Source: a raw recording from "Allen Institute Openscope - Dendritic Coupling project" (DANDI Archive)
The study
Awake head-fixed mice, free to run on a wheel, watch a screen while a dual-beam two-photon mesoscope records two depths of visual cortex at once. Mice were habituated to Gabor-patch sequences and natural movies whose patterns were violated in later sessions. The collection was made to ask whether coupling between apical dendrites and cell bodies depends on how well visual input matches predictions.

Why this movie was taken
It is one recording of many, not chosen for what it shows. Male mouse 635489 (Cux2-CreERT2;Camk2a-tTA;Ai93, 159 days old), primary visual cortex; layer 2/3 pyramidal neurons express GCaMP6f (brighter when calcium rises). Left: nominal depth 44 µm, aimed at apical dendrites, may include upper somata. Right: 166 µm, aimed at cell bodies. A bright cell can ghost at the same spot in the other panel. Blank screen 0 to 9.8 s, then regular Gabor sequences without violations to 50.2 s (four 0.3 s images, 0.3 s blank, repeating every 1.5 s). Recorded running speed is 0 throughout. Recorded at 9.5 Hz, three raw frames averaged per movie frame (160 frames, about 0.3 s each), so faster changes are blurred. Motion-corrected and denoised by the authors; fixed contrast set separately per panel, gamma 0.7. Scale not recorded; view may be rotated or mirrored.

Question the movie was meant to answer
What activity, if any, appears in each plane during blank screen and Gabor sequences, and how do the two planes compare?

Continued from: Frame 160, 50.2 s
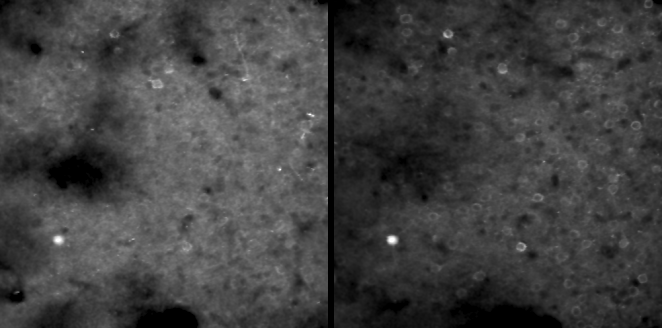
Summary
Layer 2/3 pyramidal neurons receive input on basal and apical dendrites. Their spikes, and sometimes local dendritic events, admit calcium that GCaMP6f reports. Activity here was sparse: individual somata and processes lit for about a second or less, in turn, on the blank screen (0 to 9.8 s) and during Gabors.

One deep neuron with a filled-looking nucleus brightened slightly to 0.6 s, dimmed over 20 s, then probably burst at 21.1 and 25.6 s, filling its soma and radiating dendrites. Weaker dendritic rises followed at 31.6, 37.9 and faintly 43.9 s. Fine branches cleared calcium faster than trunks, and dendrites faster than the soma. In the shallow plane, sets of dendrites recurred as units. A branching tree, probably an apical tuft, flooded from 29.0, 37.6 and 46.7 s after a partial event at 21.1 s. A second set lit at 5.0, 9.8, 16.7, 24.9, 31.6, 36.0 and 37.6 s. A third, near the edge, lit at 37.9, 41.7, 43.9, 47.0 and 49.9 s.

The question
Partly. Both planes were active during blank screen (0.9, 6.0, 9.2 s) and Gabors, with about six and five counted transient peaks per second. The deep plane mainly showed brief somatic transients (14.2, 50.2 s) and the burst neuron's dendrites (25.6 s). The shallow plane showed dendritic sets (9.8, 29.4, 37.9 s), upper somata (20.5, 48.0 s) and ghosts of deep cells at about 0.4 of their signal; ghosts in the other direction were usually weaker, near 0.15. No consistent field-wide Gabor response was visible. Transients did peak more often around the fourth Gabor than the second (57 against 18), clustering that about 2 in 100 shuffles matched. An earlier Gabor recording of this mouse clustered too, but near the third Gabor; another mouse's did not, so stimulus drive is hinted at, not proven. Coupling remains unresolved: no tuft was traced to its soma, and no sequence here violated predictions.

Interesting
1. The tree's four events, counting the partial one, start 8 to 9 s apart (20.8, 29.0, 37.6, 46.7 s) but at different points of the Gabor sequence. A slow internal rhythm fits better than one fixed Gabor. Low confidence with four events. Align a longer recording to stimulus identity, pupil size and facial movement.

2. The second set lit together twice before the Gabors took over, unevenly at 15.1 s, and mostly apart from the tree; the edge set also fired with and without the tree. Separate neurons sharing some input is moderately likely; branch-specific activation is possible. Trace them in a high-resolution stack, and image them with their somata one beam at a time to exclude crosstalk.

3. A curved shallow process followed the burst neuron's deep dendrites at 21.5, 25.9 and 37.9 s but barely responded at 31.6 s. It may be an apical branch that small bursts fail to invade, or another cell's. The failure is fairly sure, its cause is not. A filled cell, probably the same one, was already bright at this site 12 to 13 days earlier, so its indicator filling is probably chronic; nuclear GCaMP has been linked to disturbed calcium channel function (PMC5904127). Use a stack to check nucleus and connection, then targeted electrical recording with faster imaging.

